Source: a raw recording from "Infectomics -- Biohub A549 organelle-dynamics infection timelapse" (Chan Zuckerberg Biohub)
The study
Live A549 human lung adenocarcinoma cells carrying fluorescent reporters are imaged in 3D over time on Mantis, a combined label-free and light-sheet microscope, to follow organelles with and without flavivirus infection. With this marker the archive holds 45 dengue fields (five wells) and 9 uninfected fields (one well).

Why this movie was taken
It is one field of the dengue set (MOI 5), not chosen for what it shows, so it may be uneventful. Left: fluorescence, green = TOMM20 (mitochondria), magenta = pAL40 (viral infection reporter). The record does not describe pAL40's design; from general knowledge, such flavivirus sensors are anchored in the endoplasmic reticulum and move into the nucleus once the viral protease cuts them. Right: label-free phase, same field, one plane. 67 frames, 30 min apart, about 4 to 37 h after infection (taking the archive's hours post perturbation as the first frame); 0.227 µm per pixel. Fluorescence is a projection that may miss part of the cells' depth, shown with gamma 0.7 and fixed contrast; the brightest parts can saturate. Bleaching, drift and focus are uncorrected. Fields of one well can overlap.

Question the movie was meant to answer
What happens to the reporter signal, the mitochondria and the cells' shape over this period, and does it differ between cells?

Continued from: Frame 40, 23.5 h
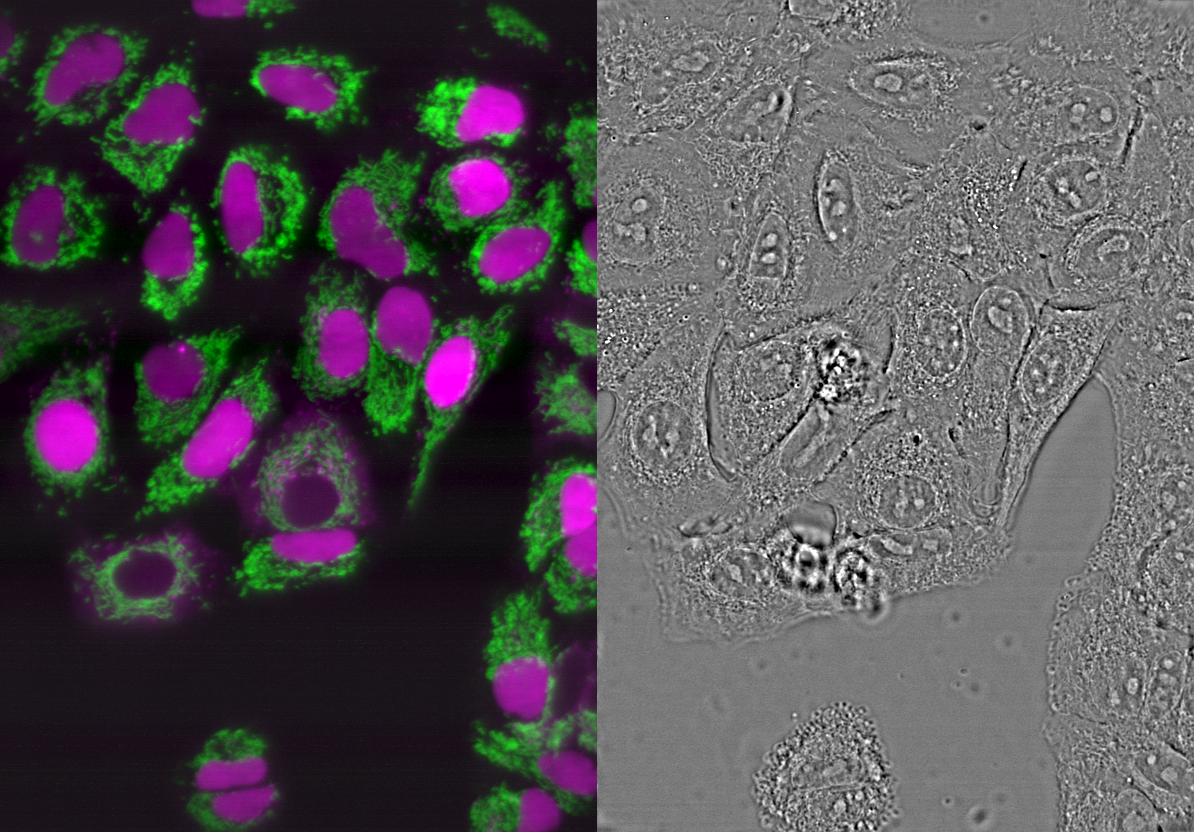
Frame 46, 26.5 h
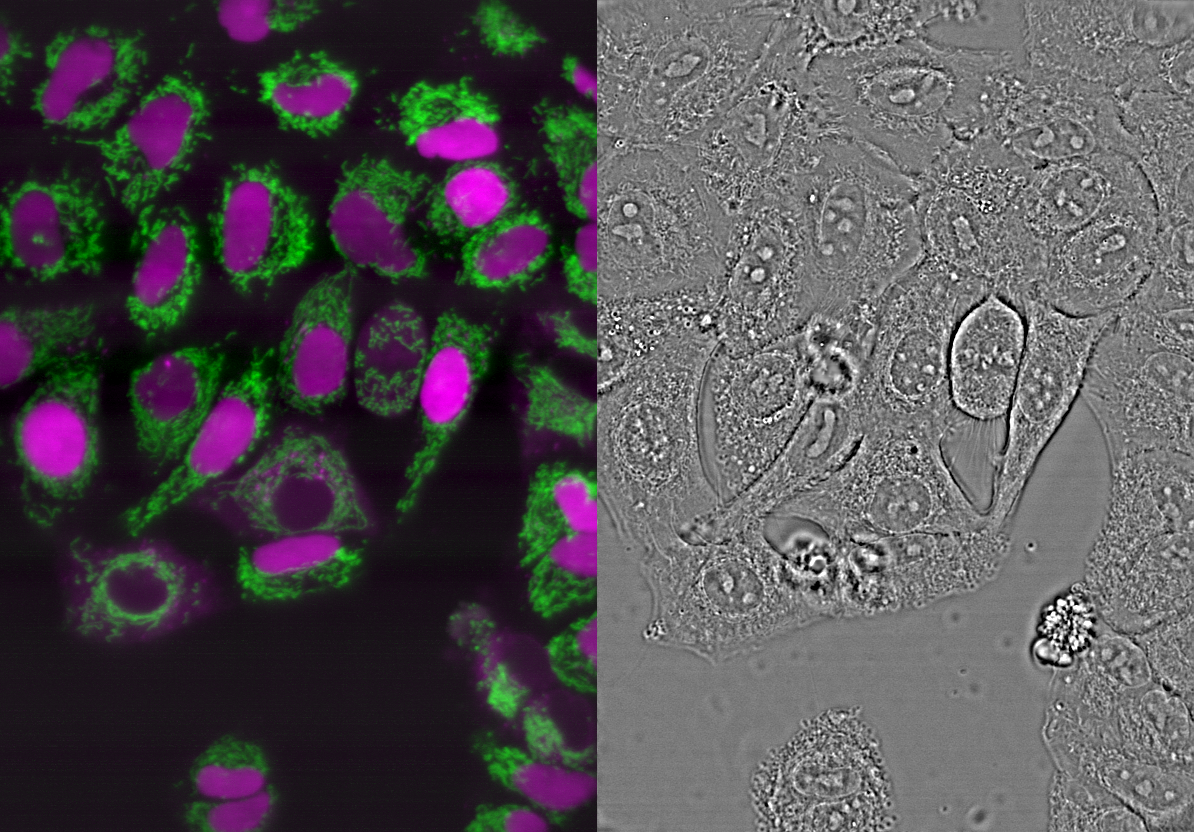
A cell with clear nuclear pAL40 now dies, so release neither prevents death nor marks it uniquely. This cell, at the edge of the group right of the gap, is flat with its nucleus intact at 25 h, blebs over its whole body by 25.5 h and is a compact cluster by 26 h. Its nuclear signal disappears and only faint TOMM20 remains. The speed again fits apoptosis, but the field's brightest cells survive, and viral and other causes cannot be separated.

The cell beside the narrow one enters mitosis. Flat at 26 h, it rounds up on retraction fibres by 26.5 h, its nuclear pAL40 dispersed and its mitochondria in separate threads and pieces around a TOMM20-poor zone. Nuclear envelope breakdown explains this, so late reporter-positive cells still divide.

The bright upper-right nucleus flattens into a bar with mitochondria on one side, probably under cytoskeletal force. Both dark nuclei stay dark, and interphase mitochondria remain largely threadlike.

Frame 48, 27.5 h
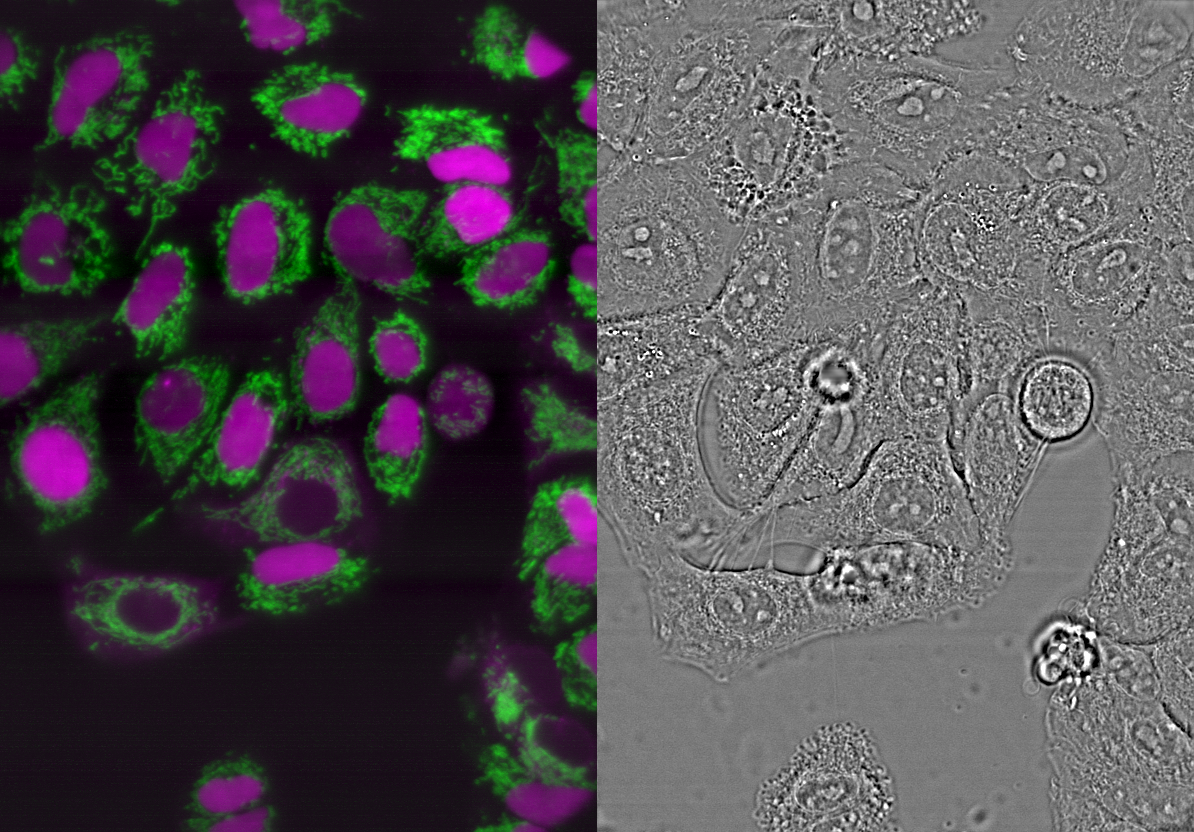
Division again tests the pAL40 pool, now in the brightest nucleus of the island. The narrow cell pulls in its tail by 27 h, its nucleus still bright, and is a sphere on retraction fibres by 27.5 h. Its pAL40 is spread through the cell and its mitochondria are short scattered pieces, as expected from nuclear envelope breakdown and mitotic fission. Strong nuclear reporter signal therefore does not prevent mitotic entry; bright daughters would confirm division. The cell beside it has already split by 27 h, and both small nuclei refill by 27.5 h as mitochondria gather around them.

A nucleus-positive cell in the upper left of the island fills with vacuoles around its nucleus, while its mitochondria spread into separate, curling threads, probably displaced by them. Swollen endosomes or dilated ER could explain this; a viral cause is unproven.

The spindle cell withdraws its tail, leaving thin fibres across the widened gap. Both dark nuclei stay dark.

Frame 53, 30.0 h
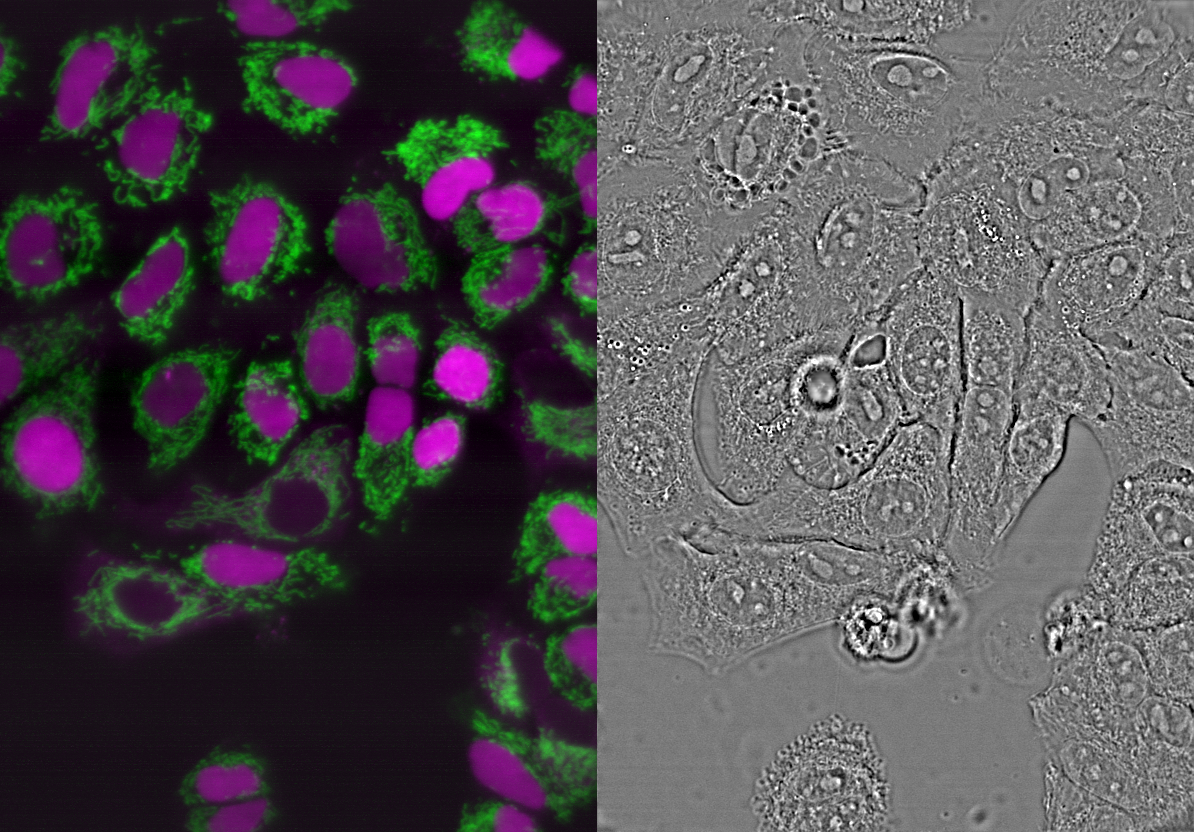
The narrow cell completes mitosis, so strong nuclear pAL40 did not block division. By 28 h it is two teardrop daughters joined at a thin waist, and by 28.5 h both nuclei are intensely bright. The neighbouring daughters stay only moderately bright, as their mother was, supporting re-import of inherited pools. Their nuclei abut, with mitochondria mostly at the far ends of the pair.

In the vacuolated upper-left cell, small vacuoles give way to fewer, larger ones, probably through fusion. The former spindle cell develops vacuoles too from 28 h while shortening, and mitochondria crowd over its nucleus; most of its vacuoles have gone by 30 h. Both cells have nuclear pAL40, but macropinocytosis or stress could explain the vacuoles as well as infection.

The latest dead cell swells into a sphere by 28 h, then a pale, fading balloon, as in secondary necrosis. Living cells close the gap near the free edge by 29.5 h. Both dark nuclei remain dark.

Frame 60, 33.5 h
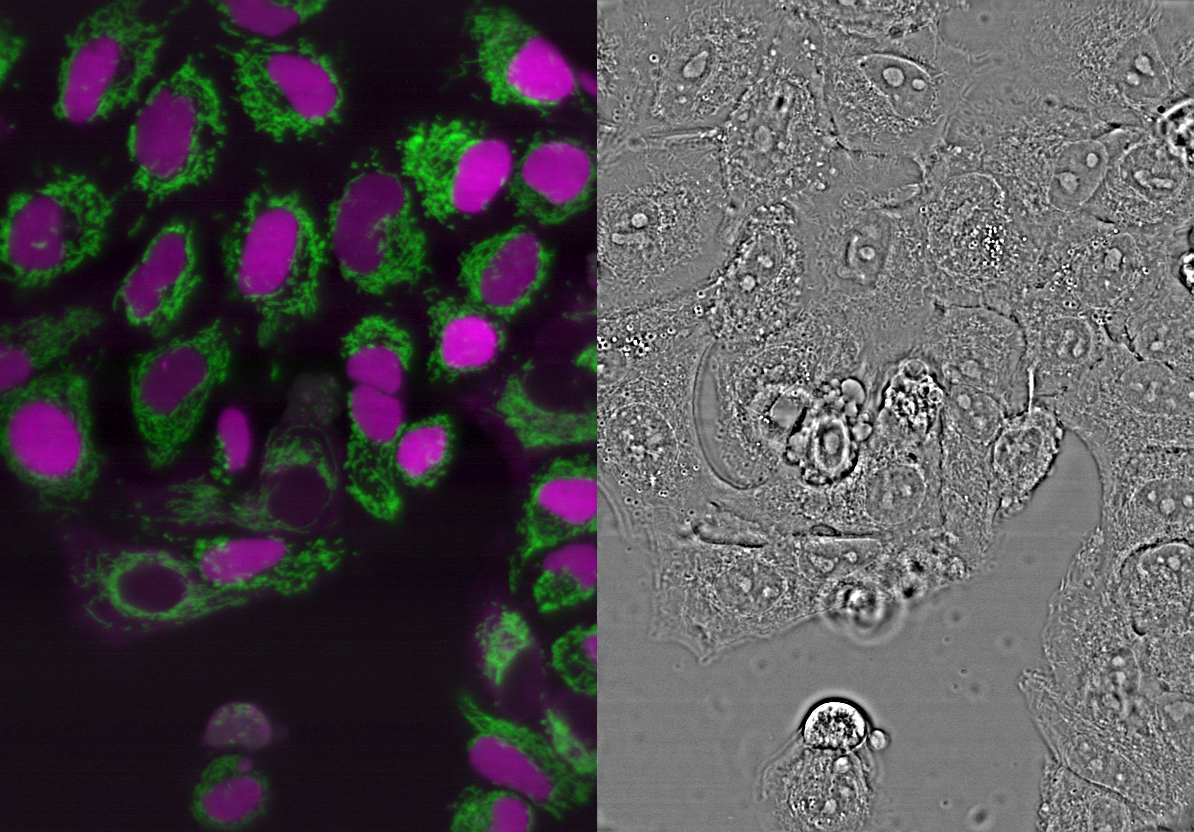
Death now reaches several nuclear-pAL40-positive cells, but not all of them. The cell left of the abutting daughters is flat at 30 h and by 30.5 h a bleb cluster with almost no nuclear pAL40 or threadlike TOMM20. It then becomes a pale body, fitting apoptosis followed by membrane failure. Two positive cells at the right edge follow, one blebbing by 31.5 h and the one below it by 32 h. Below the island, one of the isolated sisters is already blebbing at 31.5 h and rounds into a dome with weak, diffuse pAL40. Its sister stays attached with a reporter-filled nucleus, so shared inheritance did not fix a shared fate.

The former spindle cell changes more slowly: it shrinks over about three hours, and large blisters surround it from 32.5 h. By 33.5 h few mitochondria remain beside a small, narrow nucleus that still holds pAL40. Slow death is possible, but the retained pool means that its nucleus has not leaked and the change could still be reversible.

By contrast, the vacuolated upper-left cell clears most vacuoles by 32 h and keeps threadlike mitochondria, so vacuolation can be reversible. Both dark nuclei stay dark, and the brightest survive.

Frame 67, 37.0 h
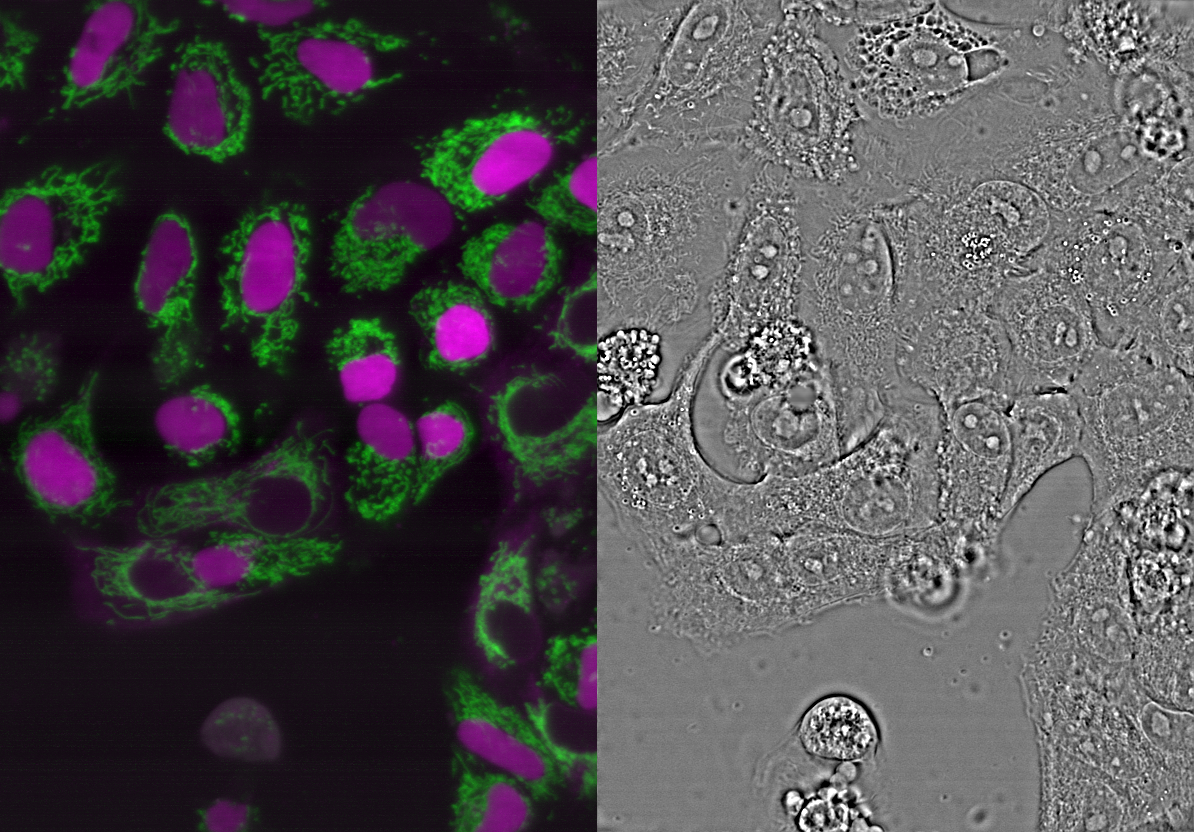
Death accelerates among cells with nuclear pAL40, as expected if dengue damage is accumulating. Two bright right-edge cells become bleb clusters, one by 34.5 h and the other by 35.5 h. The bright upper-right corner cell blebs by 35 h, a modestly positive island cell by 36 h and a left-edge cell by 36.5 h. Each loses most pAL40 and threadlike TOMM20, fitting apoptosis. The surviving isolated sister blebs at 37 h, hours after its twin, so the sisters' fates differed mainly in timing. Two uninfected fields imaged the same way show no such wave, which weakens light damage or ordinary crowding as the cause, although cell stress secondary to infection is still possible.

The former spindle cell probably recovers: its nucleus broadens by 36 h and its blisters clear as it respreads.

Vacuoles return in other cells. The lower abutting daughter fills with small ones from 34 to 35.5 h, and a bright upper cell by 36 h, yet the latter keeps threadlike mitochondria. Both followed dark-nucleus cells survive, still dark, with long mitochondria, as do at least three dark-nucleus cells along the right edge. Release may therefore mark greater risk, but many bright cells also survive with their networks intact.

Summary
A549 cells move, divide and remodel their mitochondria while dengue translates at the ER. Its protease would free an ER-anchored sensor into the nucleus. Nuclear pAL40 is weak at 4 h, rises in the first cells from about 6 to 9.5 h and is strong in many by 16.5 h. The share of positive nuclei levels off by about 20 h. Dark nuclei that were followed stay dark; several bright ones fade late, one to less than a third of its 18.5 h level.

Mitosis disperses pAL40 and daughters refill within about an hour, probably by re-importing an inherited pool. Even the brightest island cell divides (27.5 to 28.5 h). Mitochondria often fragment in mitosis and recover quickly; in interphase they mostly remain networks.

Two cells without clear nuclear signal die at 11.5 h and a modestly positive one at 20.5 h. From 25.5 h, and especially in two clusters at 30.5 to 32 h and 34.5 to 37 h, positive cells bleb and lose TOMM20 and nuclear pAL40, as in apoptosis. At 37 h many positive cells survive.

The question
The movie largely answers this. Reporter behaviour differs clearly between cells: compare 4, 11 and 16.5 h for the rise, and 23.5 and 37 h for bright nuclei beside dark ones. Among mitochondria-poor spots, those with pAL40 at least 1.5 times their surroundings go from none at 4 to 6 h to 15% at 11.5 h and about 30% from 20 h. A second dengue field (another well) follows the same course, while two uninfected fields stay at 2% or less throughout. Nuclear entry therefore depends on infection, not on thickness, light or time. Its timing matches a published ER-anchored sensor in dengue-infected U2OS cells (onset about 8 h, half-maximum about 14 h [PMC9640912]). Mitochondria show no general collapse before death. Cell shape changes through migration, mitotic rounding, vacuolation (27.5 to 32 h; 34 to 37 h) and terminal blebbing (11.5, 20.5, 25.5, 30.5 to 32 and 34.5 to 37 h). About 14 cells die here, against one clear death seen in sampled frames of the two uninfected fields, so infection probably drives most deaths. Positive cells are also the majority, the controls come from one well, and without viral staining or an inhibitor neither cleavage in each cell nor direct viral killing is proven.

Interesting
1. Daughters inherit nuclear reporter: bright mothers give bright daughters and moderate mothers moderate ones (14 and 28.5 h), and some daughters end above their mother. A right-edge division at 13.5 h leaves at least one daughter nucleus dark, and so does a division in an uninfected field for both daughters, so mitosis spreads a released pool rather than making one. Division could inflate counts of infected cells, or keep signal after protease activity falls. I am fairly sure. Lineage tracking with a protease inhibitor or an uncleavable sensor would test whether release continues.

2. Mitochondria may shorten modestly with infection. Mean TOMM20 segment length falls by about 23% from 4 to 37 h here and 34% in a second dengue field, but only 7 and 13% in uninfected ones. In A549 cells dengue protease cleaves mitofusins and impairs fusion [PMC4696832]. However, bright cells here overlap dark ones widely, and fading signal and cell density could contribute. My confidence is low to moderate. Measuring length per cell against reporter level and viral RNA would separate these.

3. Vacuolation and blistering can apparently reverse: the upper-left cell clears most vacuoles by 32 h and the former spindle cell respreads by 36 h. This could be recovery from ER or endosomal stress. Reversal is likely, the vacuoles' origin unknown. Dextran uptake, LAMP1 and ER markers would identify them.

